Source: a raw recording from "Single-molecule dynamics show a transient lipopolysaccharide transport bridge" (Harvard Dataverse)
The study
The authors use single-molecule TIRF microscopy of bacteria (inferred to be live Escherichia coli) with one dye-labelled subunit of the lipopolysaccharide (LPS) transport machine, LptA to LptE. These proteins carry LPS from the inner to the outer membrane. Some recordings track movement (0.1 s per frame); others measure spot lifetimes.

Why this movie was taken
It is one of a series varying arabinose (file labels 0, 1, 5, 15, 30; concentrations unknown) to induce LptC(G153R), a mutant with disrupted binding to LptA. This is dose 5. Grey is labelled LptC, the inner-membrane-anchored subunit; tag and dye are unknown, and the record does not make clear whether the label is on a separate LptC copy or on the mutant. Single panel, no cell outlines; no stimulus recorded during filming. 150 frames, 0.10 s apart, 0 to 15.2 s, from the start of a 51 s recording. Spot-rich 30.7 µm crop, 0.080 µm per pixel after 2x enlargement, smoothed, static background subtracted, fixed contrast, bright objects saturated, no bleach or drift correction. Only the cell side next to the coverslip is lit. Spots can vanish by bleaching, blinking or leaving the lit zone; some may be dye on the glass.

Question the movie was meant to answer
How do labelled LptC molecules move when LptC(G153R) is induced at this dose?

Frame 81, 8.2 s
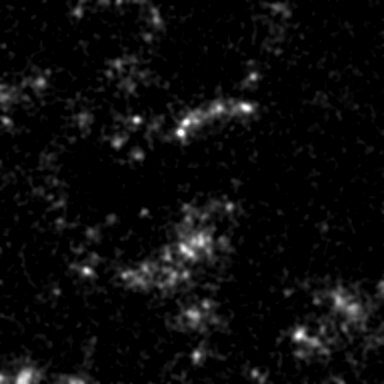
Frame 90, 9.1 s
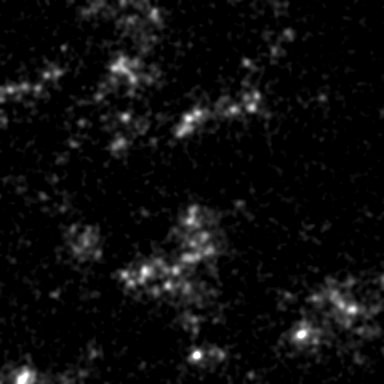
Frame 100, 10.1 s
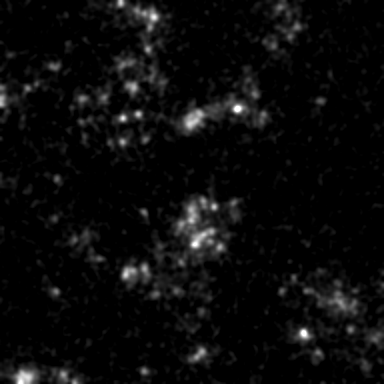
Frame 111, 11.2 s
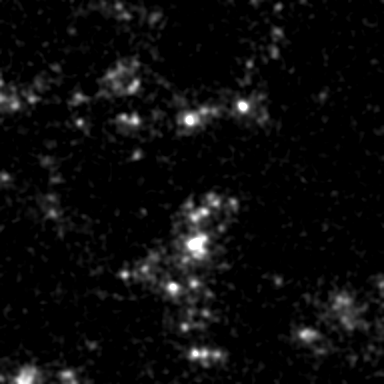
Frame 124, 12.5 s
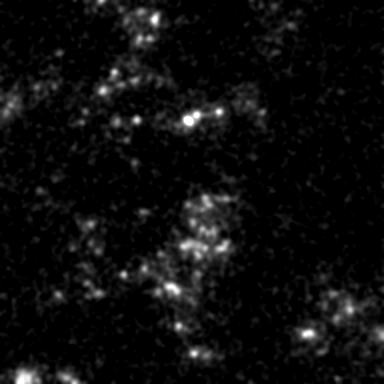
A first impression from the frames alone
The edge candidate shifts one way between two resting positions instead of wandering. Seen: LptC here stays near one position in sampled frames from 0 to about 7 s. It then moves by roughly 0.6 to 0.7 µm toward the group between about 8 and 11 s, and stays near the new position to 15.2 s. The notes recorded creep; the sampled frames suggest plateau, shift, plateau. The lone off-cell spot holds its place over the same period, so stage drift does not explain it. Inference: occupancy may pass from one restrained site to another, a restrained LptC group may slide, or a loosely attached cell pole may move. The apparent speed, about 0.2 µm/s, is much slower than free membrane diffusion but faster than the tens of nanometres per second known for MreB and wall synthesis, so wall growth is unlikely to drive it.

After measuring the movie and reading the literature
A bright LptC patch creeps along a cell edge
One bright patch of labelled LptC at the edge of a bacterial cluster crept about 0.6 micrometres in roughly 4 seconds and then stayed put, but it had already been drifting, so slow random wandering or a slipping cell could explain it.

LptC sits in the inner membrane and, when linked through LptA to the outer membrane, should be nearly still. The first reader saw a bright LptC spot that seemed to rest, move and rest again. What follows concerns one spot in one movie.

What could not be tested comes first. Whether the host cell itself moved is unknown: registering it without the spot failed a planted-shift control, and this movie has no phase image. Directed motion was not established. The source paper could not be opened.

The shift is real. The spot goes from x about 298 px near 7 s to 306 px by 11-12 s, about 0.6 µm, at 0.10-0.17 µm/s. Five other isolated spots in the movie moved only 0.06-0.22 µm, so the stage did not drift; a sixth moved 0.46 µm. Exchange between two fixed sites is rejected by a test that recognised simulated exchange. Three fixed sites, however, fit as well as one moving spot, and the spot dims and broadens near frames 108-112 before brightening again. The late spot may therefore not hold the same molecules.

The first rest is not real. Before the shift the spot drifted about 0.3 µm away from the group and turned back. Its 10-frame x means vary by 94 nm before the shift and 7 nm after it. The history is wander, shift, late plateau, and the excerpt ends at 15 s.

Random motion remains sufficient but is not proven. Mean squared displacement is roughly linear to 3 s, with D near 0.005-0.006 µm²/s, and 27% of simulated random tracks fit a plateau-ramp-plateau as well. Chance shifts this large occur in 1-7% of tracks along x, or 5-22% in any direction, for D 0.004-0.006, but in under 1% for D at or below 0.003. Apparent D was higher during the shift than before or after it. Those last two results speak against a uniform random walk.

For a moving cell tip: the place left behind darkened. Against: the upper part of the group barely moved, and weak signal still trails the spot.

In four other movies only three isolated spots could be followed, none moving, so repetition is untested. The nearest paper opened describes slow random motion of polar chemoreceptor clusters; only the LptC example is left as new. The most likely account is a slow random excursion of an LptC patch, with a slipping cell second. It is an ordinary, ambiguous track of low interest.

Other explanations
1. The cell or its tip moved (about 30%). For: the left tail moved with the spot, and peak signal in the vacated strip x 288-295 fell from 234 to 59. Against: the upper part of the group shows 0-2 px shifts, and faint signal still trails the spot (34 vs 20). Untested for the host cell, and no phase image exists for this movie. A spot at (195,355) shifted (4,-5) px over the same period (r 0.89), but it lies 8.7 µm away and the right half of its own cell gave no reliable match (r 0.49), so it is only weak evidence of cell movement; it may be another slow LptC patch.
2. Several molecules appearing and fading along the cell end (about 10%). For: three fixed sites fit as well; dim, broad frames 108-112. Against: compact single spot through frames 72-106.
3. A restrained LptC group released and re-held, or actively moved (about 8%). For: quiet end, faster D during the move. Against: no early plateau, one case, randomness not rejected.
4. Exchange between exactly two fixed sites (about 1%). Rejected.
5. Stage drift (under 1%). Static spots.
6. MreB or wall synthesis: 0.10-0.17 µm/s is well above tens of nm/s (established knowledge).

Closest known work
Nearest opened: PMC6202326 (passages), E. coli chemoreceptor clusters. It cites earlier work that polar clusters move randomly within about 30 min while lateral ones do not. Same: slow random motion of a membrane-protein cluster near a pole. Differs: chemoreceptors, far longer times. What is left as new is only one LptC example over seconds.
PMC5852019 (passages): inner-membrane TolA is slowed when linked to outer-membrane proteins. Same: a trans-envelope link restrains an inner-membrane protein. Differs: colicin-induced, no single shift.
PMC5147803 (passages): TonB and FepA confined to 0.27 and 0.18 µm radius. Same: confinement. Differs: single molecules, no move between positions.
PMC5776091 (search opening only): EI clusters whose speed falls with size. Differs: phosphotransferase protein.
PMC10842706 (source; not openable).

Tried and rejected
A permissive tracker hopped between speckles (67-100% of tracks per movie 'moved' at least 0.5 µm); its counts were discarded for the strict tracker. Block registration was weak for several blocks, half-maximum cell edges jumped, and the host-cell registration failed its planted control. A check failed on an array edge and was replaced by a check. The correlation of this spot with the one at (195,355) (r -0.85) was dropped: two drifting curves correlate easily and the spots are 8.7 µm apart. Processing: the movie is a 15 s excerpt of 51 s, smoothed and enlarged 2x. Enlargement and smoothing broaden spots but cannot shift one by 8 px while others stay still; clipping in 83 of 150 frames can bias width and brightness. Cutting at 15.2 s can make a wandering spot look as if it has reached a plateau. The image is a projection, so movement around the cell or out of the lit zone is not seen.

